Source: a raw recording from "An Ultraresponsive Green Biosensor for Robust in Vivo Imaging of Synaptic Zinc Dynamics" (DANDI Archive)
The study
The authors express hpGRISZ, a genetically encoded green sensor that brightens with extracellular (synaptic) zinc, by virus in neurons of mouse auditory cortex. They ask whether it can report sound-evoked synaptic zinc in vivo, before and after infusion of the zinc chelator ZX1 or of artificial cerebrospinal fluid (ACSF).

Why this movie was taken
It is one of several ACSF control recordings, to be compared with ZX1 recordings. Mouse SY0530 (male C57BL6/J), right auditory cortex, wide-field, 470 nm excitation. Top row: before infusion, mean of 24 trials; bottom: after, 28 trials begun 58 min after the top row's ended. Left: fluorescence, contrast set separately for each row. Right: dF/F against the 1 s before the sound, middle half of trials averaged at each pixel, smoothed, dim pixels damped; mid-grey is no change, white +0.6%, black -0.6%. Clip 0 to 8.4 s, 85 frames, each averaging two frames taken at 20 Hz. Broadband sound (6-64 kHz, 60 or 70 dB pooled, 100 ms) starts at 1.5 s in both rows. No scale given. Bleaching, movement, stray light and blood flow are uncorrected; single trials cannot be seen. The picture may be rotated or mirrored.

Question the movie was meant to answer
Does fluorescence change after the sound, where and when, and does this differ before and after ACSF infusion?

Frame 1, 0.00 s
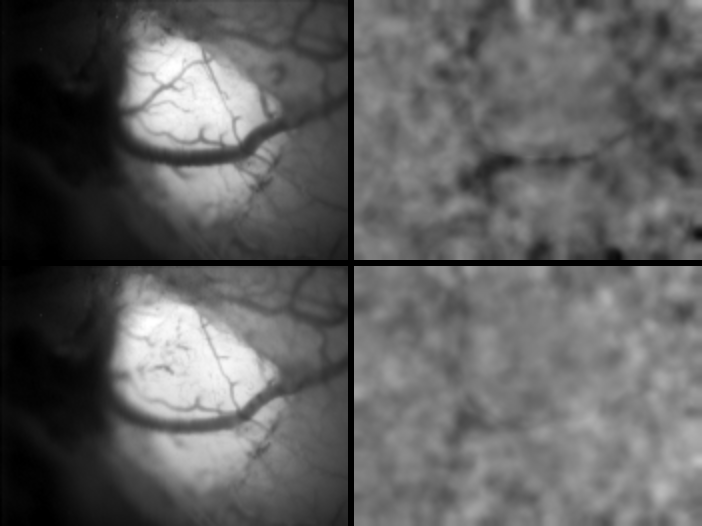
Auditory cortex here is at rest, 1.5 s before the sound. In cortex generally, a subset of glutamatergic neurons uses the transporter ZnT3 to load zinc into synaptic vesicles. Firing releases it with glutamate, and it modulates NMDA and other receptors before it is cleared. Neurons carrying hpGRISZ should brighten as zinc reaches the sensor outside the cell, so sound-driven release could appear as a small rise in fluorescence. ACSF contains no chelator, so this control asks whether a response survives infusion and elapsed time alone.

The bright patch is probably the strongly expressing cortex, though illumination and autofluorescence contribute. A large surface vessel and its branches cross it as dark lines because haemoglobin absorbs both excitation and emission, so blood flow can also alter the signal. After infusion, the large vessel remains, but some fine branches in the patch have faded and irregular dark marks have appeared, perhaps from the infusion pipette or a little blood.

The expressing patch sits near zero dF/F in both rows, with no organised activity. Before infusion, darkening follows the large vessel, fainter afterward; since no sound has played, this is spontaneous vascular change or slight movement rather than zinc. Raw brightness cannot compare zinc between rows, as their contrast differs.

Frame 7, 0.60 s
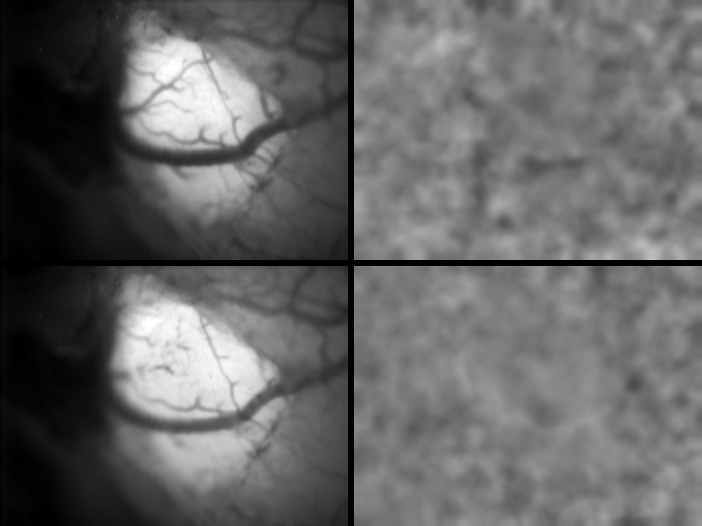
Auditory cortex stays at rest, with no organised fluorescence change inside the expressing patch in either row, so there is no sign of zinc release above the noise before the sound.

What fluctuates is the vessel and the patch's margin. Before infusion, the darkening along the large vessel weakens within the first 0.1 s, then comes and goes as a short segment. After infusion, a thin bright crescent appears along one edge of the patch and its adjoining vessel at 0.1, 0.3 and 0.4 s, and is missing in the frames between and after. Synaptic zinc should follow active tissue rather than outline a border. Pulse or breathing probably nudges the brain or changes vessel calibre slightly, and a tiny shift looks large where bright tissue meets dark.

The calmer maps from 0.5 s are partly expected, because the reference second begins there. These flickers set the caution for later: a real response should fill cortex between vessels and last several frames.

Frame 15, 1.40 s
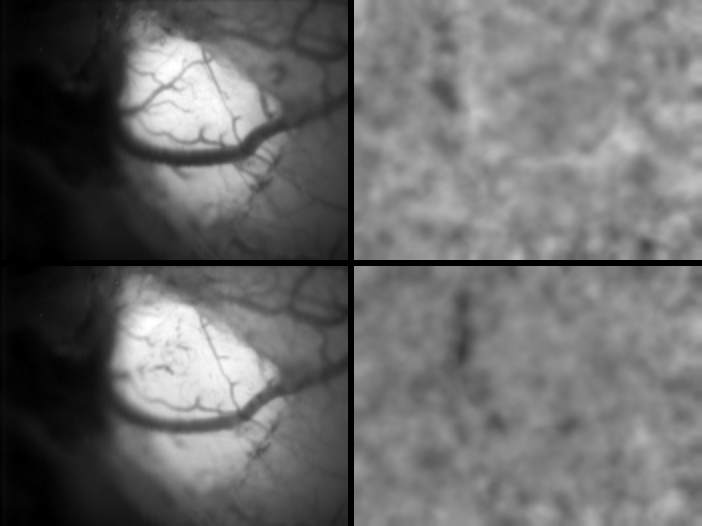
Auditory cortex is still in its resting state in the last tenth of a second before the sound. In both rows the expressing tissue between the vessels stays near zero dF/F, so neither shows a spontaneous or anticipatory zinc signal above the noise.

The vessel and the patch margin keep fluctuating, now with a change of sign. After infusion, the margin and adjoining vessel brighten at 0.7 s, fade by 0.9 s, and part of the same margin darkens at 1.4 s. Such a reversal at a steep brightness edge supports the earlier guess of tiny brain movement, probably from breathing or pulse. Before infusion, the large vessel goes from a dark segment at 0.6 s to faintly bright at 1.3 to 1.4 s, which small displacement or a change in calibre or blood content could explain.

This whole interval lies within the reference second, so its average is held near zero. The vessel's brightening precedes the sound, so if it continues afterward it should not be counted as evoked.

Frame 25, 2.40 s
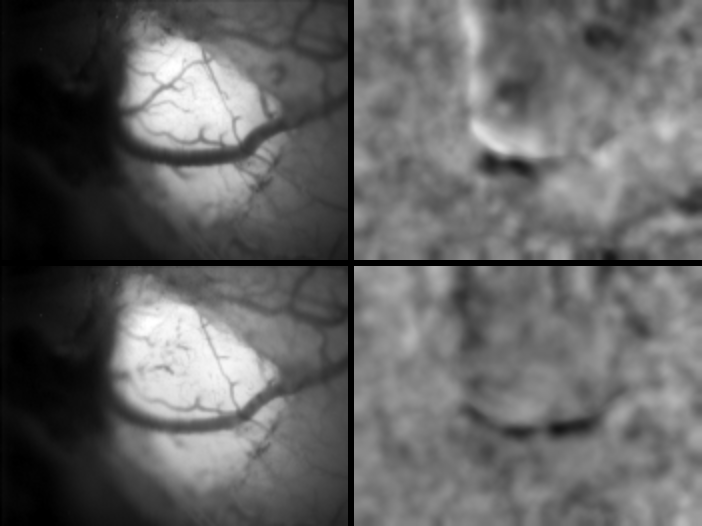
Auditory cortex probably responds to the sound, weakly, in both rows. Tissue around and beyond the large vessel's bend brightens from about 1.7 s, reaches +0.2 to +0.3% between 1.8 and 2.1 s, and is fading by 2.4 s. The brightest part of the patch stays near zero, while its side toward the bend rises about 0.1% before infusion. A delay of 0.2 s suits neural activity. Zinc reaching weakly expressed sensor could cause it, but so could flavoprotein autofluorescence, which in mouse auditory cortex appears 0.2 to 0.3 s after sound onset and peaks near 0.6 s (PMC3714279). Before infusion some of the rise preceded the sound, so drift contributes.

The brain also moves. Before infusion, the patch margin flares at 1.5 s, the first frame with sound, fades by 1.9 s and returns from 2.0 s with a bright upper vessel edge above a dark band. After infusion, margin and vessel darken most at 1.6 s. Sounds can trigger startle-like movements in mice within 50 ms (PMC9905016), but weaker edge changes were already present at 1.3 to 1.4 s.

After infusion, the vessel stays dark to 2.4 s except near 2.0 s. A dark spot forms inside the patch before infusion from 2.3 s, possibly vascular.

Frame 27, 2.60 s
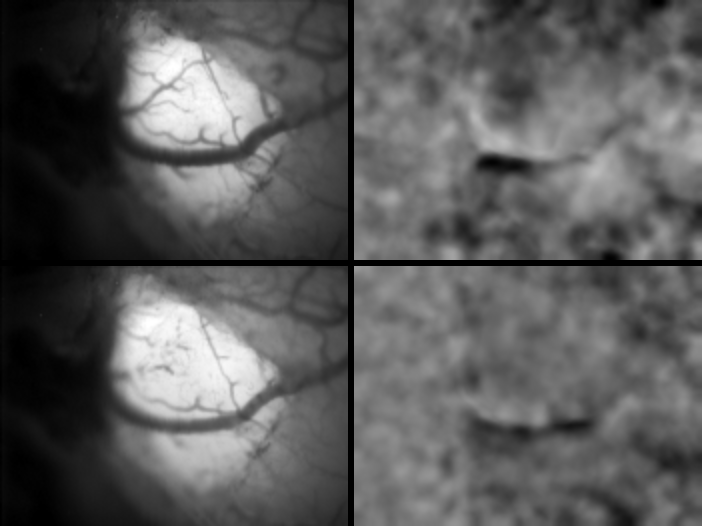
Blood inflow is probably beginning to overtake the early sound response. The brightening around the large vessel's bend has fallen by 2.6 s to about zero before infusion and -0.2% after it, and tissue farther out is 0.15 to 0.2% below baseline in both rows. The expressing patch dims too, by about 0.1%. A sensor that brightens with zinc would not give darkening during release, whereas in mouse auditory cortex haemodynamic signals follow the sound by about 1.2 s (PMC3714279), and added haemoglobin absorbs light.

Before infusion, a dark spot inside the patch lasts through all three frames, close to where fine surface vessels branch. It may be local blood inflow, though drift is possible. No matching compact spot appears after infusion, where those branches had faded.

The large vessel behaves differently in the two rows. Before infusion, its dark band nearly disappears at 2.5 s and returns at 2.6 s as the bright margin fades, too fast for dilation and more like movement. After infusion, the vessel stays dark throughout, which suits a slower change in calibre or blood volume, but a faint bright edge at 2.6 s suggests displacement contributes.

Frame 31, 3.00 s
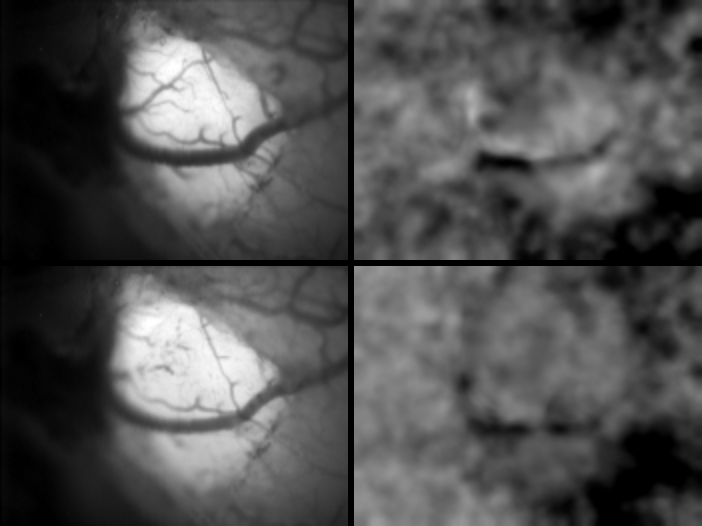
Blood is probably now increasing across much of the imaged cortex, most strongly in dim tissue beyond the large vessel's bend. There a broad darkening deepens from about -0.3% at 2.7 s to -0.5% at 3.0 s, on nearly the same schedule in both rows. The expressing patch dims less, by 0.1 to 0.15%, also in both. Unlike the edge flicker, this grows over successive frames and fills an area. Haemoglobin would dim sensor and tissue autofluorescence alike, and mice expressing GFP, which does not report activity, also dim after some sensory stimuli (PMC12119086). Agreement between two separate trial sets favours a sound-locked change, though silent trials are lacking. A change in the lamp alone should not dim one region several times more than another.

Before infusion, a brighter area persists beside the vessel's bend. It could be a remnant of the early response or displacement, and after infusion that tissue has darkened instead. The dark spot inside the patch before infusion persists through 3.0 s, so it outlasts single-frame noise and still fits local blood inflow.

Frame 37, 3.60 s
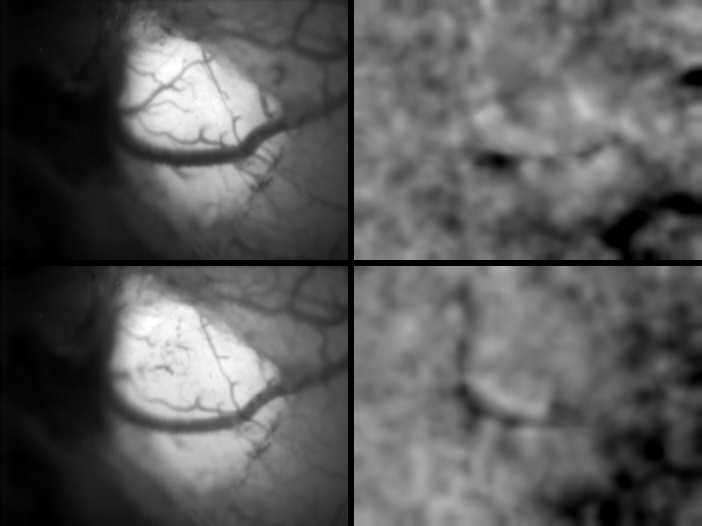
Blood volume outside the expressing patch probably peaks and begins to fall back. The darkening beyond the large vessel's bend is deepest at 3.1 to 3.3 s, about -0.5% in both rows, and eases only to about -0.4% by 3.6 s, contracting to a curved band before infusion and scattered spots after it. The expressing patch recovers faster, from about -0.15% at 3.1 s to near zero by 3.4 to 3.6 s in both rows. This shared turning point in two separate trial sets makes a sound-locked haemodynamic response more plausible, though silent trials are still lacking. The band's shape could be a vessel lagging behind the tissue, but none clearly matches it.

Zinc release remains unproven. Before infusion, brightening near the bend persists but shifts, and from 3.3 s a small bright spot grows inside the patch, close to a fine branch. Arising nearly 2 s after a 100 ms sound, it could be late zinc, but vessel narrowing or movement is as likely. After infusion, a bright line inside a dark rim appears along the patch margin and vessel from 3.3 s, pointing to slight displacement.

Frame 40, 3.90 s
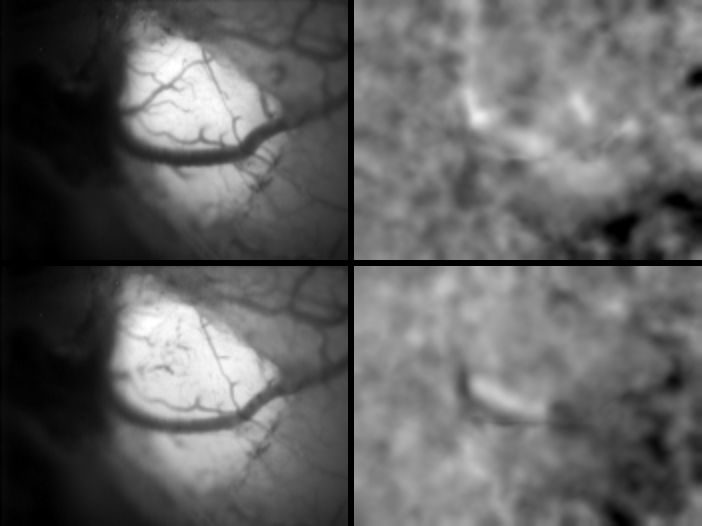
Fine surface vessels are probably losing some blood or narrowing before infusion. The spot inside the patch, brightest at 3.8 s and still present at 3.9 s, is elongated and lies along a fine oblique branch. Less haemoglobin there would let more fluorescence through, perhaps as inflow recovers, though lateral shift is possible. Late synaptic zinc should instead fill the tissue between vessels. That tissue does begin to rise before infusion, to about +0.1% by 3.9 s, and stays near zero after it. The rise coincides with easing of the outer darkening, so departing blood is the simpler explanation.

The brain probably remains slightly displaced too. Before infusion, the patch margin brightens while the large vessel's dark band fades from 3.8 s. After infusion, the bright strip and dark rim beside that vessel persist throughout, favouring a slower shift or calibre change over pulsation alone. Similar siting in both rows allows a sound-linked body or vascular response.

Outside the patch, the darkening breaks up before infusion and becomes more diffuse afterward, easing to about -0.3% in both rows, so any blood-volume recovery is patchy and incomplete.

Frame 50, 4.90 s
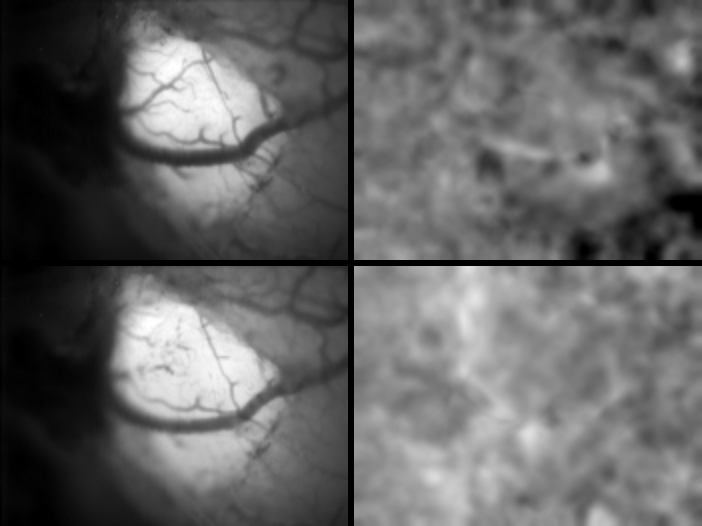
Blood volume probably rebounds in both rows, but on different schedules. Before infusion, the expressing patch rises to about +0.15% at 4.2 s and is back at zero by 4.8 s, while the outer darkening eases to about -0.3% near 4.2 s and then begins to deepen again. After infusion, the outer darkening thins steadily and is nearly gone by 4.9 s, when the patch stands at about +0.1%. Less blood than at rest would let more light out. Late zinc cannot be excluded, but brightening also reaches tissue outside the patch in both rows, so it is not specific to the sensor. The difference in timing cannot be credited to ACSF.

Before infusion, the elongated spot along a fine branch is strongest at 4.0 s, about +0.4%, and fades into its surroundings by 4.5 s. Lasting about a second, it still suits transient narrowing or blood loss better than noise. A second bright spot appears on the large vessel near its bend from 4.2 to 4.6 s, where movement or calibre change is likely.

After infusion, the bright strip weakens by 4.4 s and the dark rim flickers and fades. The patch margin brightens at 4.9 s, so the brain may be shifting again.

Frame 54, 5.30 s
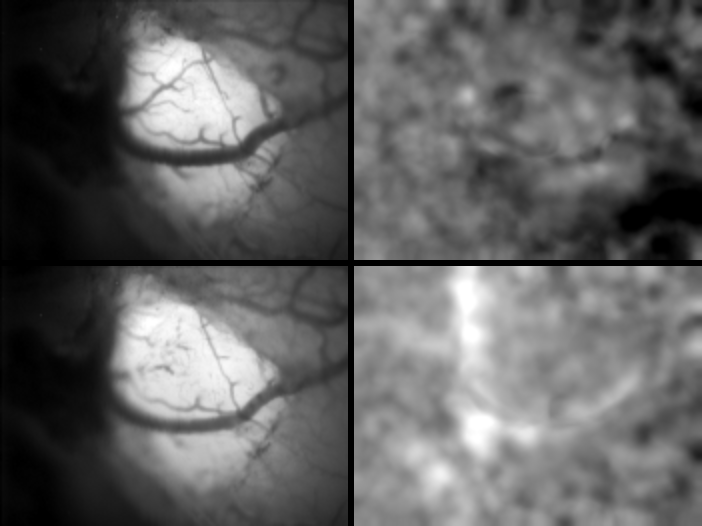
The brain probably keeps shifting after infusion. The patch margin, already bright, flares at 5.0 s, weakens at 5.1 s and returns strongly by 5.3 s. Brightening along the large vessel spans most of its course by then. The rebound within 0.2 s suits breathing or pulse motion, while a slower shift or vessel narrowing may underlie the more persistent vessel signal. Synaptic zinc should fill the expressing tissue, which stands only about 0.1% above baseline, and neighbouring tissue outside has brightened too.

Before infusion, blood volume probably rises again. The strong darkening in dim tissue outside the patch deepens back to about -0.5% and spreads, and the expressing patch falls to about -0.1%. A dark spot builds inside the patch from about 5.1 to 5.3 s, beside an oblique surface branch that has faded in the lower row. Blood refilling or dilation there could absorb more light, though movement is possible. Nearly 4 s after the sound, this second darkening could be a slow vascular oscillation or drift, and it cannot be assigned to the sound.

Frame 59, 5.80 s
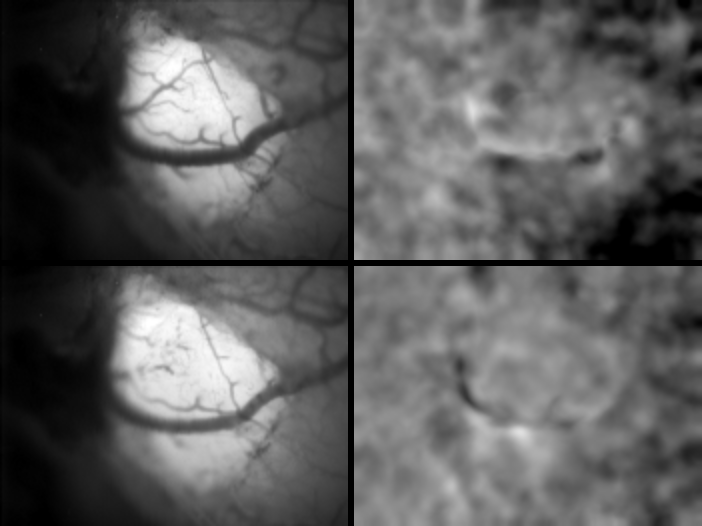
The brain probably moves rhythmically with breathing after infusion. The patch margin flares at 5.3 s, weakens, flares again at 5.6 s, then darkens along its lower part by 5.8 s. With the flare at 5.0 s, this spacing of about 0.3 s falls in the usual range of mouse breathing, although trial averaging should cancel any rhythm not aligned across trials, and three flares are few. The large vessel's brightening largely fades by 5.8 s, which weakens my suggestion at 5.3 s of vessel narrowing.

Before infusion, a bright upper edge and dark lower edge reappear along the large vessel, again favouring displacement. The dark spot inside the patch persists throughout, about 0.2% below its surroundings, while the margin beside it flickers. That steadiness favours slow blood refilling or dilation over movement. Strong darkening persists in the dim tissue outside.

After infusion, the outer tissue beyond the bend begins to darken again, so blood volume there may be rising a second time. The expressing tissue stays within 0.1% of baseline in both rows, so late zinc release is not resolved.

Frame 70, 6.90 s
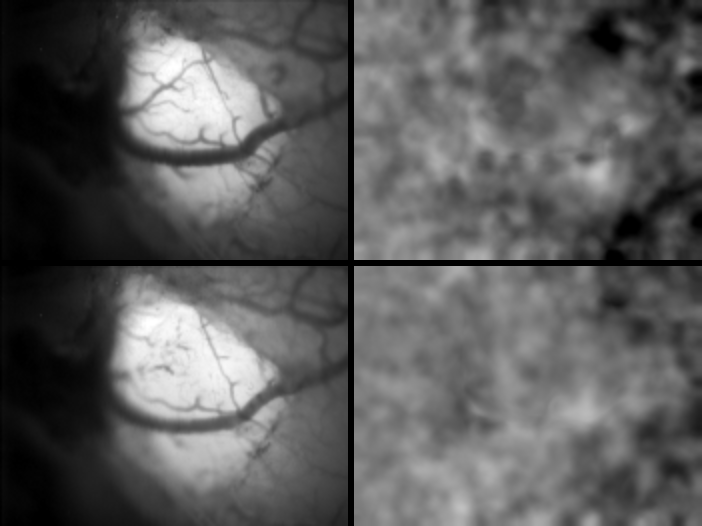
Blood volume probably rises a second time after infusion. Tissue beyond the large vessel's bend, nearly back to baseline at 4.9 s, darkens again to about -0.3% between 6.0 and 6.4 s and then eases. Before infusion, the same tissue stays strongly dark, near -0.45%. The second wave in each row could be a slow vascular oscillation, but without silent trials its link to the sound is uncertain.

The brain settles near its pre-sound position by 6.9 s in both rows. After infusion, the patch margin swings from dark at 5.8 s to a strong flare at 5.9 to 6.0 s, which is gone by 6.1 s. This fourth flare keeps the 0.3 s spacing I noted at 5.8 s, which supports breathing; none as strong follows. Before infusion, the outline along the margin and large vessel persists to about 6.7 s, then fades, as a slower shift would.

Near the vessel's bend, a small bright area lasts through most of the interval in both rows, fluctuating in strength. Reduced blood or residual displacement is likelier there than zinc, some 5 s after a brief sound. The expressing tissue is near zero after infusion and drifts to about -0.1% before it.

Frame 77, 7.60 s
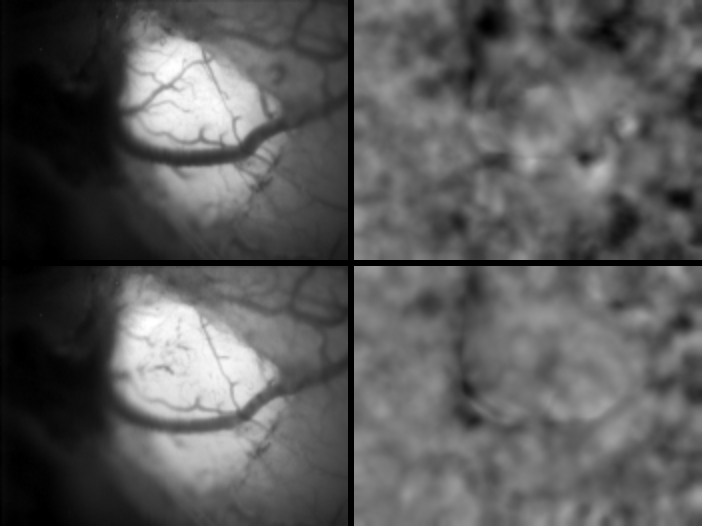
The brain is still moving in both trial sets, so the settling I described at 6.9 s was only a pause. Before infusion, the patch margin brightens at 7.0 to 7.1 s, nearly vanishes at 7.2 s, partly returns at 7.4 s, and darkens along its upper part by 7.6 s. After infusion, the same margin darkens strongly at 7.2 to 7.4 s, then the darkening moves toward the large vessel. Synaptic zinc could not plausibly make one border brighten and dim this quickly; breathing or small body movements could.

Before infusion, the vessel's bend keeps a dark spot beside a bright one throughout, sharpening from 7.4 s, as if the vessel has shifted slightly sideways or changed calibre. The dark spot inside the patch strengthens from 7.0 s and is still about 0.2% below its surroundings at 7.6 s, though its outline blurs. Lasting while the border reverses, it fits a slow local rise in blood volume better than the fast motion. Outside the patch, darkening shrinks unevenly. The expressing tissue shows no sustained, patch-wide rise, so late zinc remains unresolved.

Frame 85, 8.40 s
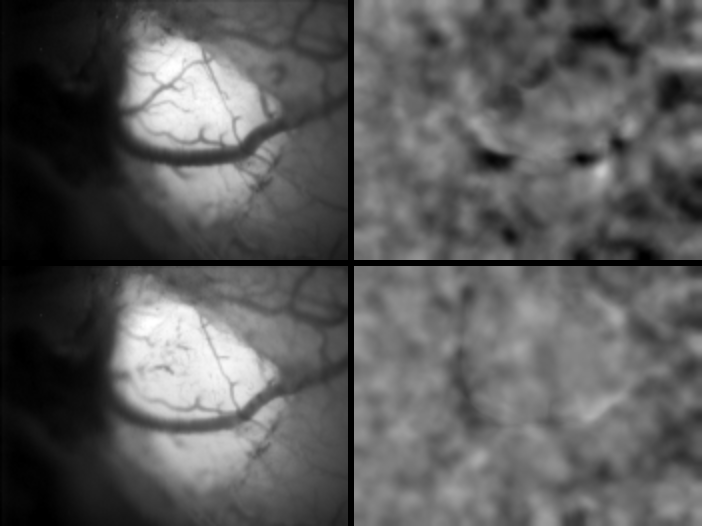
The brain and its surface vessels end the clip still displaced from their pre-sound state. At 8.1 s the same patch margin is bright before infusion and dark after it. The dark margin nearly vanishes at 7.9 s, returns strongly by 8.1 s and weakens by 8.4 s, again too fast for zinc clearance and closer to breathing or body movement. Before infusion, the bend's dark-bright pair persists throughout, suggesting a lasting sideways shift or calibre change beneath the faster motion. The dark spot inside the patch also stays, about 0.2% below its surroundings, so local blood volume may remain raised.

The expressing tissue has returned to zero after infusion but ends about 0.1% below its pre-sound level before infusion, where drift or bleaching is as likely as blood. Dim tissue outside is recovering, to about -0.3% before infusion and -0.1% after it. Late zinc release is therefore not seen in either row. What the two rows share is the brief brightening near the bend soon after the sound, and its survival here suggests that ACSF and elapsed time do not abolish the response; these maps cannot tell whether it is zinc.

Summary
In auditory cortex, ZnT3-containing glutamatergic terminals are known to release zinc with glutamate, and hpGRISZ should brighten when that zinc reaches it outside the cell. Here a weak, brief brightening of +0.2 to +0.3% appeared around and beyond the large vessel's bend from about 1.7 s, 0.2 s after sound onset, and ended by about 2.4 s. It occurred in similar places before and after infusion. The brightest part of the expressing patch did not share it.

Blood and movement probably dominated the rest. From about 2.6 s the outer tissue darkened to -0.5% at 3.1 to 3.3 s in both rows, and the patch dimmed by 0.1 to 0.15%, probably as haemoglobin increased. Before infusion, the patch overshot to about +0.15% at 4.2 s and the outer tissue recovered only partly before darkening again by 5.3 s. After infusion, the outer tissue recovered by 4.9 s and dipped again near 6.2 s. The patch margin and large vessel flickered before the sound and throughout afterward, often reversing within 0.1 to 0.3 s, which fits slight brain displacement. Inside the patch before infusion, a dark spot was present for most of the time after 2.3 s, weakest near 4.5 s, and a bright streak along a fine branch lasted from 3.3 to about 4.5 s; both were probably vascular.

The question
The movie answers the question partly. Fluorescence does change after the sound. A small early rise near the bend (1.7 to 2.2 s) is followed by a larger, broader fall (2.6 to about 4 s), and both appear before and after ACSF with similar size and place. The early rise therefore survives infusion and elapsed time in this mouse. Part of it before infusion was under way before the sound, so its size there is uncertain.

Whether it is zinc is not answered. Flavoprotein autofluorescence in mouse auditory cortex has similar timing, appearing at 0.2 to 0.3 s and peaking near 0.6 s, with haemodynamic signals following at 1.2 s (PMC3714279). In five other mice of this study an early rise before infusion was larger, about +0.3 to +0.7%. It became smaller after ZX1 in all three chelator mice, but also fell somewhat in the two ACSF mice. That supports a zinc contribution in general without proving it here.

The rows differ in edge polarity at 1.6 and 8.1 s, in recovery of the outer darkening, and in the spots inside the patch. With one recording per condition and no silent trials, these differences cannot be assigned to ACSF.

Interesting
1. The early rise lay in dimmer tissue near the bend, not in the brightest patch. The sound-responsive field may sit beside the densest expression, or the signal may be flavoprotein. I am fairly confident of the rise because both rows share it, less of its source. Mapping the responsive field and imaging a zinc-insensitive sensor with the same sounds would test it.

2. The outer tissue darkened about 1.1 s after the sound in both rows and then darkened a second time, by 5.3 s before infusion and near 6.2 s after it. The first is probably a sound-evoked rise in blood volume that cuts the early brightening short; the second may be a slow vascular oscillation. I am fairly confident of the first, not of the second. Silent trials and reflectance imaging at a wavelength where oxy- and deoxyhaemoglobin absorb equally would test both.

3. The patch margin often reversed sign. It flared in the first frame with sound before infusion, and flared about every 0.3 s from 5.0 to 6.0 s after it. A startle-like movement and breathing may shift the brain. I am fairly confident of displacement, but not of its cause. Image registration with respiration and body-movement recording would test it.

